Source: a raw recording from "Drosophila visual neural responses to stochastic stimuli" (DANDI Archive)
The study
The authors image neurons of the motion-detection circuit in the optic lobe of living fruit flies viewing visual stimuli, and alter ion channel expression in single cell types to ask how the timing of excitatory and inhibitory inputs relates to the speed tuning of direction-selective T4 and T5 cells.

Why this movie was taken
It is one of many recordings in the collection, made to measure response dynamics of individual cell types; other flies carry RNAi against the calcium channel cacophony in CT1. This is a control female with no manipulation listed. The inhibitory amacrine cell CT1 expresses GCaMP6f (brighter when calcium rises); the file label includes "Lobula", presumably the region imaged. One grey panel shows two-photon fluorescence (930 nm excitation). The clip lasts 59.69 s (195 frames, about 0.31 s apart), from raw frames 3621-4400 of 11577 at a stated 13 Hz (the series header says 3 Hz, taken as an error). Four raw frames are averaged per frame, so fast changes are blurred. Smoothing is 1 px, contrast is fixed, scale is unknown. Stored frames appear motion-corrected, so jumps and black margins can occur. Horizontal stripes or uniform flicker are probably stray stimulus light. What was shown, and when, is not stored.

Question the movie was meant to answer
How does calcium in CT1 vary over time and from place to place while a control fly is in a visual stimulus session?

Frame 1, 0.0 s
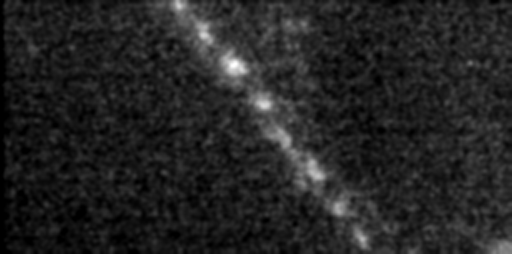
CT1 is a single giant GABAergic amacrine cell that, as connectomic and imaging work shows, sends a small terminal into nearly every visual column, both in medulla layer 10 and in the first lobula layer. The beaded strip here is most likely the lobula sheet of terminals cut edge-on: roughly eight swellings in single file, joined by dimmer stretches that probably include thin connecting neurites. Each swelling is probably one column's terminal, or a few overlapping ones.

In the lobula, CT1 terminals receive OFF-pathway input, notably from Tm1 and Tm9, and inhibit T5 dendrites, supplying delayed inhibition that helps make T5 direction-selective. Because the links between terminals are so thin, earlier work found them electrically nearly isolated, so one cell can act as many local units. Voltage-gated calcium channels such as cacophony would shape each terminal's calcium, intact in this control; GCaMP6f follows that rise with its own lag.

At this moment calcium-dependent fluorescence is uneven: one terminal is clearly brightest, its neighbour next, while others glow moderately. A single frame cannot separate higher calcium from more indicator or better focus. Repeated rises and falls at individual terminals would reveal activity; shared timing would suggest common stimulus drive.

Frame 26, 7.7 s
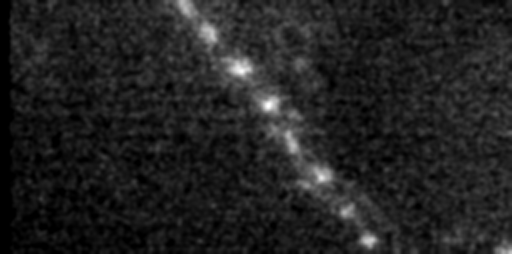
CT1's lobula terminals went through one cycle of low, high and low calcium signal, tied to how the stimulus light behaved. The row was dim to 1.5 s while stray light was steady and striped, then rose together by about 45% within 0.7 s as the stripes gave way to light that fluctuated from moment to moment around much the same mean. Signal dipped near 3 s, peaked at 4.3 s, and dropped by about a fifth within 0.6 s when stripes returned near 7 s.

Shared timing fits visual input reaching many columns at once better than spread along the thin neurites, which earlier work finds nearly isolate the terminals. A change in average brightness is not seen, so flicker is the better candidate drive: OFF-pathway inputs that respond more strongly to darkening than to brightening would deliver net excitation and open calcium channels. This is an inference, because the stimulus is not recorded.

The last terminal behaved differently. It kept rising, to about 1.7 times its own average by 6.5 s, while the others stayed near or slightly above theirs, then fell with the row. That lasted many frames and could be local input, though a local change of plane near the edge of view remains possible.

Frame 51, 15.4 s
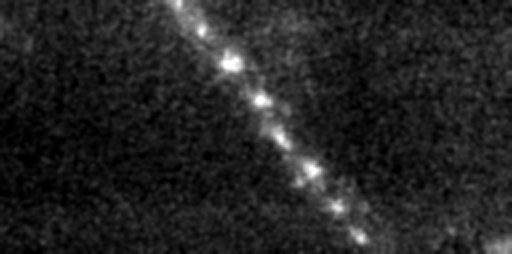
CT1's lobula terminals stayed in a second shared low and then stepped back up. The whole row was dim from about 7.4 to 11.7 s, rose by about a fifth at 12.0 s and reached a peak near 13.8 s, about 50% above the low. It then varied but stayed mostly high to 15.4 s. A low held for over 4 s, then a step, looks like two levels of drive rather than a slow swing.

The step follows the stimulus light closely. Steady, striped stray light accompanied the low, and the rise began as the stripes vanished and the light started to fluctuate. Mean stray light barely differed between the two states, so darkening of the scene is not supported as the cause. Flicker driving OFF-pathway inputs, with calcium channels then admitting calcium faster than pumps remove it, is the simpler guess.

The terminals moved largely together. At 9.8-10.2 s the one three beyond the brightest was stronger than the rest, but only for two frames and near the usual frame-to-frame scatter, so separate column signals are not shown.

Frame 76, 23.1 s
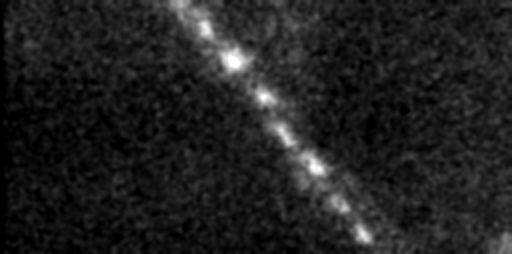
CT1's lobula terminals went through a third shared fall, low and recovery, so a repeating drive now looks more likely than chance drift. The row was still high at 16.6 s, lost about a quarter of its signal over the next 2 s, sat on a low level to 21.5 s, and rose by about 40% between 21.5 and 23.1 s. Each level lasts about 5 s, giving a repeat near 10 s.

The light follows the same beat: stripes begin at 16.6 s, hold through the low and vanish by 21.8 s, when the stray light begins to fluctuate instead. Its mean does not change, so the terminals appear to gain calcium during flicker and lose it during steady light, rather than following brightness. OFF-pathway inputs with rectified responses could do this, reopening calcium channels whenever flicker resumes.

The recovery was shared. At 21.8 s the terminal three beyond the brightest led slightly, but the two between had caught up by 22.2 s, a difference of one frame that noise can produce. Row signal summed across the terminals is little affected by sideways blur, so blur does not explain the low, though a depth change is not excluded.

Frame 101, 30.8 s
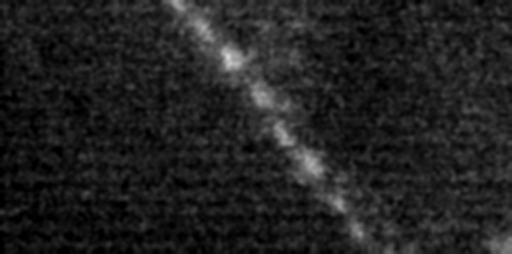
CT1's lobula terminals held a shared high and then dropped abruptly into a fourth low, about 10 s after the third. The row stayed high until 26.8 s, lost almost 30% of its signal by 27.4 s, and remained low to 30.8 s with a faint bump near 29.5 s and its weakest moment near 30.5 s.

A fall completed in about 0.6 s is compatible with calcium pumps clearing the ion promptly once excitation is withdrawn, as seen through GCaMP6f; a gradual waning of input is not needed. The drop coincides with the return of steady, striped light at 26.8-27.1 s. The stray light had been fluctuating around the same mean just before, so loss of flicker, rather than brighter light, is the better candidate for reduced OFF-pathway drive. If calcium controls release here, GABA inhibition of T5 would weaken during this low.

The terminals dropped together, each by a similar share. Softer outlines at 28.3 and 30.8 s may trim the peaks, but the row's total signal is low throughout.

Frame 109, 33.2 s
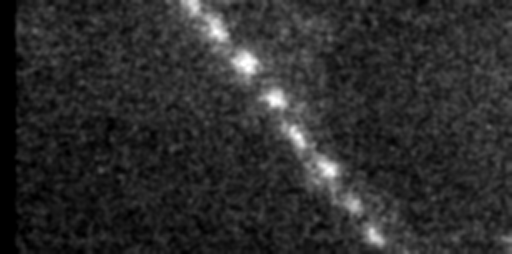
CT1's lobula terminals came out of their fourth shared low and regained calcium along the whole row, probably because excitatory OFF-pathway input returned and calcium entry again outpaced clearance. The row stayed low until 32.0 s, was about 20% brighter at 32.3 s, about 30% at 32.6 s and about 45% by 33.2 s. Stripes were gone by 32.0-32.3 s and the stray light then fluctuated around the same mean, so the rise again goes with flicker rather than with a darker scene.

The recovery is not just tissue coming back into register. The terminals smear sideways at 32.9 s, but the summed signal of the row had already risen before that smear, and sideways blur only spreads it. Sharper outlines at 33.2 s probably exaggerate the last step in peak brightness.

The brightest terminal and the one three beyond it were slightly ahead at 31.7-32.3 s, yet all the central terminals had recovered to a similar degree by 32.6 s. A lead of about one frame is within the scatter, so lasting timing differences between terminals are not shown.

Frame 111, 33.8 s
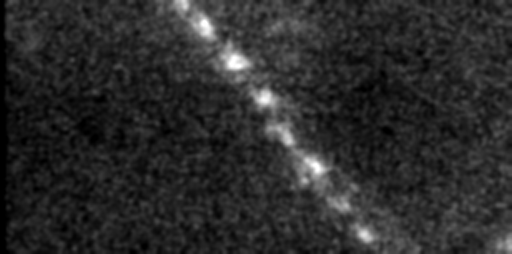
CT1's lobula terminals held the high calcium they had just regained: 0.6 s later the whole row is still bright, within about 6% of its level at 33.2 s, and the brightest terminal, its neighbour and the one three beyond it keep their rank. GCaMP6f decay could account for part of such a short hold. Still, with no clear common fall, calcium entry is probably still roughly matching clearance. The stray light shows no stripes and goes on fluctuating, which is compatible with flicker continuing to drive OFF-pathway inputs but adds little to that guess.

The terminal two beyond the brightest became somewhat dimmer and more irregular in outline. That could be local calcium clearance, but a slight change in imaging plane would also expose different parts of its arbor, so I would not call it a separate response.

The row and the frame margin shift together here, pointing to motion-correction jumps rather than to any change in the cell.

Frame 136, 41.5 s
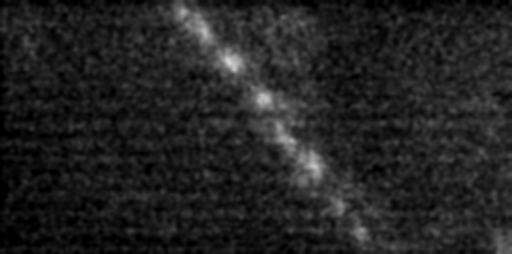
CT1's lobula terminals stayed high and then fell sharply into a fifth shared low, about 10 s after the fourth began, so the rhythm persists. Calcium signal held until 36.9 s, lost over a quarter of its strength by 37.5 s, and stayed low to 41.5 s apart from a small shared rise around 39.1-39.7 s. The drop takes about 0.6 s, so excitation is probably withdrawn quickly and clearance then outpaces entry.

Stripes appear faintly around 37 s as the fall begins and are clear by 38.2 s. They replace light that fluctuated around the same mean, so the low again goes with steady light and not with added brightness. Repetition makes a stimulus link more likely but does not show cause.

At 37.5 s the terminal just beyond the brightest was still strong in its core while the one three beyond had dimmed, but that one had recovered by 37.8 s and the others scattered similarly. Such one-frame differences, with blurred outlines, do not show local input. The brightest terminal keeps its rank even now, supporting lasting differences in input, channels or indicator level.

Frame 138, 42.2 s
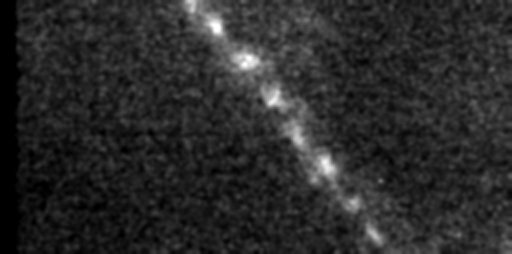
CT1's lobula terminals came out of their fifth shared low, most likely as OFF-pathway input returned and calcium channels reopened across many columns. The row was still dim at 41.8 s under striped, steady light, but by 42.2 s the stripes had faded and every terminal was brighter, the whole row by about a fifth. GCaMP6f can report a calcium rise within about 0.3 s, so the speed is possible. The order again fits drive that begins when flicker replaces steady light.

The terminals also sharpened as the tissue shifted: the one just before the brightest changed from a diffuse streak to a compact spot. Sharpening alone would raise peaks without adding to the row's total, and the total rose, so calcium probably contributes; a change of imaging depth could still add something. No staggered recovery is visible, as expected if the terminals regain their drive together.

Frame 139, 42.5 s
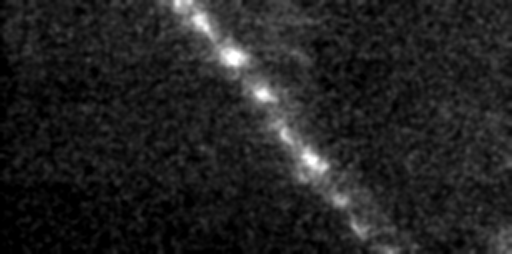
CT1's lobula terminals are probably still regaining calcium after the fifth low, as excitatory input keeps calcium channels open and entry outpaces clearance. Row signal grew by another fifth in 0.3 s, and the brightest terminal, its neighbour and the one three beyond it all gained while the surrounding background darkened, so added stray light does not explain the gain. That darkening is one swing of light that is now fluctuating, which fits flicker as the drive.

The terminal two beyond the brightest shows a thin curved streak and a smaller gain, and the last terminals did not clearly gain at all. Weaker local input is possible, but differences this size in one frame are within the usual scatter.

Calcium alone would not reshape terminals. The neighbour condensed from a ragged patch into a compact spot, and the row moved as the dark margin vanished, pointing to a motion-correction jump. Better alignment or a slightly different plane therefore probably accounts for part of the peak gain and its unevenness.

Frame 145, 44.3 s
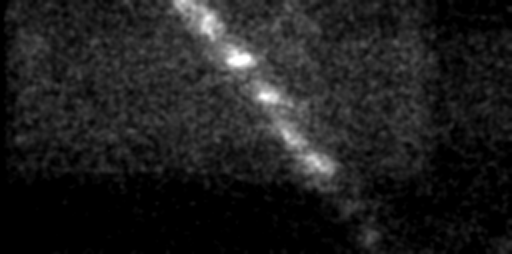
CT1's lobula terminals finished recovering from the fifth low and then kept their calcium fairly high, with calcium entry roughly matching clearance. The row was crisp and bright at 42.8 s, when the terminal two beyond the brightest also gained signal, so no terminal is left behind in this recovery.

The row then eased by about 15% to 43.4 s, still well above its level in the low. It spread into streaks by 43.7-44.0 s, but the brightest terminal and its neighbour were compact and bright again at 44.3 s. During the streaks the peaks fell while the row's total signal did not, which fits misaligned or moving tissue better than calcium clearance. No stripes accompany this episode and it falls outside the 10 s rhythm, so it is not another shared low.

The last terminals nearly vanish at 44.3 s because a motion-correction margin covers them in some averaged frames, so their calcium cannot be judged.

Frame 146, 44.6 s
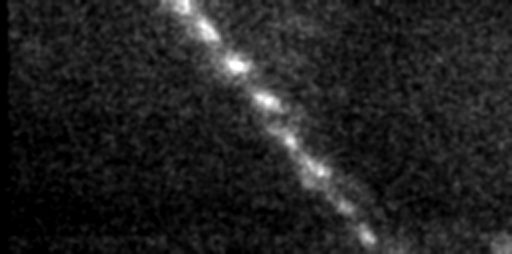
CT1's lobula terminals probably still hold the fairly high calcium they regained after the fifth low, with entry roughly matching clearance. The last two terminals reappear as compact spots now that the margin no longer covers them, so their near-disappearance at 44.3 s was not calcium loss. The brightest terminal and its neighbour stay strong, and the whole row is again visible at once.

The terminals two and three beyond the brightest show sharper, brighter cores, but their signal drew in from diffuse patches as the row shifted. Better alignment explains this more simply than new calcium entry, and it supports reading the 43.7-44.0 s dip as largely blur. The background also darkened, so stray light did not add to these peaks; continued OFF-pathway drive is compatible but not tested by this step.

A faint looped strand between the neighbour and the next terminal may be fine CT1 arbor, now resolved by the sharper view.

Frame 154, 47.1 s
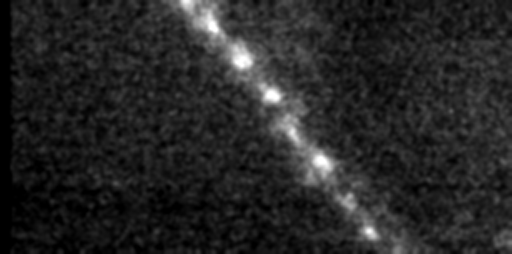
CT1's lobula terminals kept the high calcium they regained after the fifth low for another 2.5 s, with entry through calcium channels still roughly matching clearance. Row signal at 44.9-45.2 s was among the strongest of the recording and was almost as strong at 47.1 s, when the brightest terminal, its neighbour and the one three beyond it are compact and bright. No clear stimulus stripes appear before 47.1 s, so the hold is compatible with continuing OFF-pathway input. The raised state has now lasted about 5 s, as in earlier cycles, so the terminals show little sign of adapting to whatever drives them.

The one sharp dip in peaks, at 46.2 s, is probably not calcium clearance. The terminals merge into a continuous band as a motion-correction margin appears, then separate by 46.8 s with the same rank order, while the row's total signal stays high. Tissue movement, perhaps from the fly itself, would do this.

The brightest terminal stays strong from 44.9 to 45.8 s while its neighbour softens, but that neighbour also loses its outline just before the smear, so independent calcium signalling is not shown.

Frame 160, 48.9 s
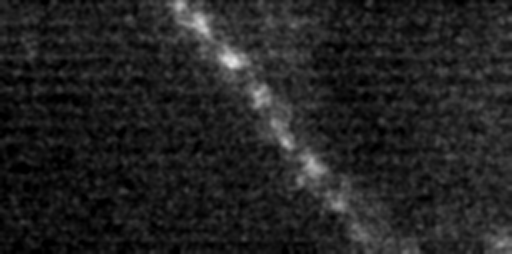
CT1's lobula terminals dropped into a sixth shared low, as excitatory drive was withdrawn and calcium clearance outpaced entry. The row lost about a quarter of its signal between 47.1 and 47.7 s and then drifted a little lower to 48.9 s. Stripes emerge over the same steps and are clear at 47.7 s, about 10 s after the previous stripes, so the rhythm holds. Mean stray light does not rise lastingly, so the fall again goes with steady light replacing flicker.

Blur is not enough to explain it. The neighbour of the brightest terminal and the one three beyond it lost their compact cores by 47.4 s while the tissue and margin shifted, but the total signal of the row fell as well. A change of plane may have contributed.

The terminals fell together. The brightest dimmed by 47.7 s and partly recovered at 48.3-48.6 s, while its neighbour stayed well below its 47.1 s level. Their difference is only slightly larger than frame-to-frame scatter, so weaker local input or calcium entry at the neighbour is possible but not shown.

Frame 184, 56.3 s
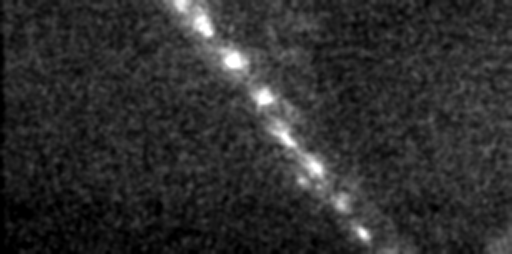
CT1's lobula terminals stayed in the sixth shared low and then regained calcium along the whole row, probably as OFF-pathway input returned and entry through calcium channels again exceeded clearance. The row was low until 52.3 s, weakest near 50.8 s, then stepped up by about 30% between 52.3 and 52.9 s and crept higher to a strong level at 56.3 s. A fast step followed by a slow climb suggests drive that switches on quickly, with calcium still accumulating slightly over the next seconds.

Stripes were still strong at 51.7 s and gone by 52.3 s, when the stray light began fluctuating around the same mean, so the step again follows a switch from steady to flickering light.

This cycle gives good evidence that calcium really changes. Terminals were diffuse at both 50.2 and 53.8 s, yet clearly brighter at 53.8 s, and the row's total signal, which sideways blur barely alters, rose too. A change of depth remains possible.

The brightest terminal was already near its mean level at 51.4 s, but it and its neighbour both rose at the same step; the neighbour's sharper core at 55.1 s reflects focus more than a late calcium rise.

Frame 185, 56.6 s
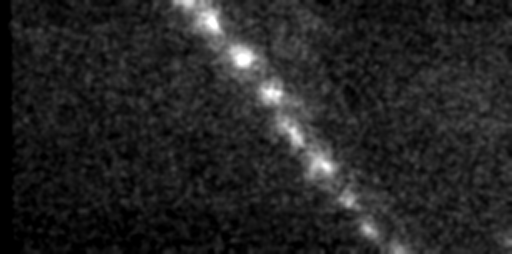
CT1's lobula terminals still hold the calcium they regained after the sixth low, with entry through calcium channels close to matching clearance. Row signal changed by only about 2% in 0.3 s, the brightest terminal keeps its compact, strong core, and the whole row remains visible without clear stimulus stripes, which is compatible with continuing OFF-pathway input.

The neighbour lost peak signal, and the terminal two beyond the brightest softened slightly. The neighbour's single core spread into a wider, lobed patch while its total signal barely changed, and the small spot beside the terminal three beyond the brightest disappeared, while the row and margin shifted together. Misalignment or a slightly different plane through the arbor explains these changes more simply than slower calcium entry. The background darkened too, as part of the continuing light fluctuation. I would not call this the start of a seventh decline.

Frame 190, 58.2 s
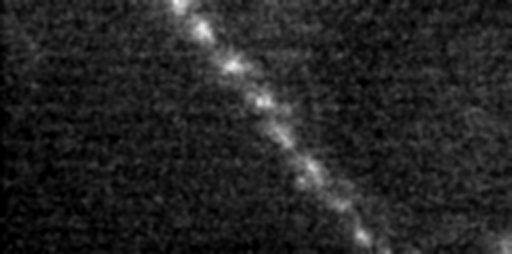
CT1's lobula terminals dropped into a seventh shared decline, probably as OFF-pathway excitation was withdrawn and calcium clearance outpaced entry through calcium channels. The row stayed bright until 57.2 s, then lost about a quarter of its signal in about 0.6 s and remained low through 58.2 s. Stripes emerge over the same interval and are clear by 57.8 s, about 10 s after their return near 47.5 s, so the rhythm holds. Average stray light does not rise; its fluctuation stops, which again points to loss of flicker as the change in drive.

Calcium probably contributes most of the drop: at 57.8 s the brightest terminal is again fairly compact, yet clearly dimmer than at 56.9 s, and the row's summed signal falls with it. Outlines widened at 57.5 s and spread at 58.2 s, which lowers the peaks further.

The neighbour regained a compact, bright core at 57.2 s before fading with the row. No terminal clearly leads this fall, as expected if many columns lose drive together.

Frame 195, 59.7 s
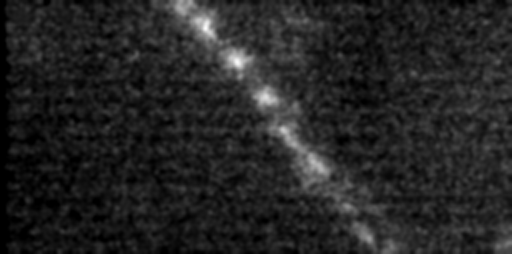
CT1's lobula terminals remain in the low-calcium phase of their seventh decline, with reduced excitation probably keeping calcium entry modest. The row's total signal stays within about 7% of one low level to the end, with no sustained further fall and no clear recovery. All terminals dimmed and spread at 58.5 s, then partly regained compact cores by 58.8-59.1 s, which fits brief blur better than calcium clearing and re-entering. Striped, steady light persists through this stretch, as in every earlier low, which is compatible with OFF-pathway inputs being less active when the light does not flicker.

The neighbour outshone the brightest terminal at 59.1 s, but the original rank was back by 59.7 s. A swap this brief, with outlines changing, is not good evidence of independent signalling.

The clip ends before any recovery, so this cycle cannot test the sequence of stripes fading and calcium rising. Across the minute, shared switching between a low and a high level, with a cycle of about 10 s, is the strongest result. Lasting brightness differences between terminals are clear, but their cause is not, and local calcium events are not securely separated from movement.

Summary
CT1 is one giant GABAergic amacrine cell with one terminal per visual column. In the lobula, Tm1 and especially Tm9 contact these terminals, which in turn contact T5 dendrites (PMC6338461). Imaging elsewhere finds that each terminal is excited by darkening over a small patch of the visual field (PMC8371135). The terminals are nearly isolated electrically, so shared activity more likely reflects common input.

Here, a row of about eight swellings, probably column terminals, switched together between two calcium levels, each lasting about 5 s. Low phases ran from the start to 1.5 s and over about 7-11.7, 17-21.5, 27-32, 37-42, 47.5-52 and from 57.5 s to the end. High phases filled the gaps and averaged about 25% brighter, with a similar gain at every terminal measured. Rises and falls were mostly complete within about 1 s, and the highs then crept up by about another tenth. Lows coincided with steady, striped stray light, highs with stray light that fluctuated about three times more around the same mean. Flickering stimulus light, rather than darker light, is therefore the likelier drive; OFF-pathway inputs that respond more to darkening than to brightening would add calcium entry during flicker. Sideways smears at 32.9, 43.7-44.0 and 46.2 s were probably tissue movement or misalignment. They fell in the high phases and do not explain the rhythm, because summed row signal follows it too.

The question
The movie answers this partly. Over time, CT1 calcium follows a shared two-level rhythm with a cycle of about 10 s, if the stated 13 Hz rate is right. It switches within about a second of each change in the light. A depth change locked to the stimulus is not excluded, and the stimulus itself is unrecorded. Other recordings show a similar alternation of light without the same response: in two other controls, one changed little and one had no consistent change. Stimulus or imaged region may differ, so this result should not be generalised.

From place to place, one terminal is brightest in almost every frame, but indicator level or focus could explain that. No terminal consistently leads or lags. The main candidate local event is the last terminal, which kept rising to 6.5 s while the others did not. Independent column signals are otherwise not established.

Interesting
1. Calcium rises when stray light starts to fluctuate and falls when it becomes steady, at all six rises and all six falls, with no change in mean stray light. This could mean that rectified OFF-pathway input makes CT1 respond to flicker contrast rather than luminance. Confidence is high for the association and moderate to low for the cause. Test with logged full-field flicker of varied contrast at fixed mean, plus a calcium-insensitive red marker.

2. Highs last about 5 s without sagging, and terminals remain visible at lows. Sustained calcium could support graded, tonic GABA release onto T5 with little adaptation. Confidence is moderate for the lack of adaptation and low for release. Test with longer flicker while imaging CT1 calcium and GABA, and compare with cacophony RNAi in CT1. In two such RNAi recordings, one cell was about 8% lower in the stripe-free phases and the other was flat, but differences in stimulus or region could explain this.

3. The last terminal climbed to about 1.7 times its own average by 6.5 s, then fell with the row when stripes returned. It could have received stronger local input in its patch of the visual field. Confidence is low, since it happened once and near the edge of view. Test by mapping receptive fields, normalising to a red marker and imaging volumetrically.

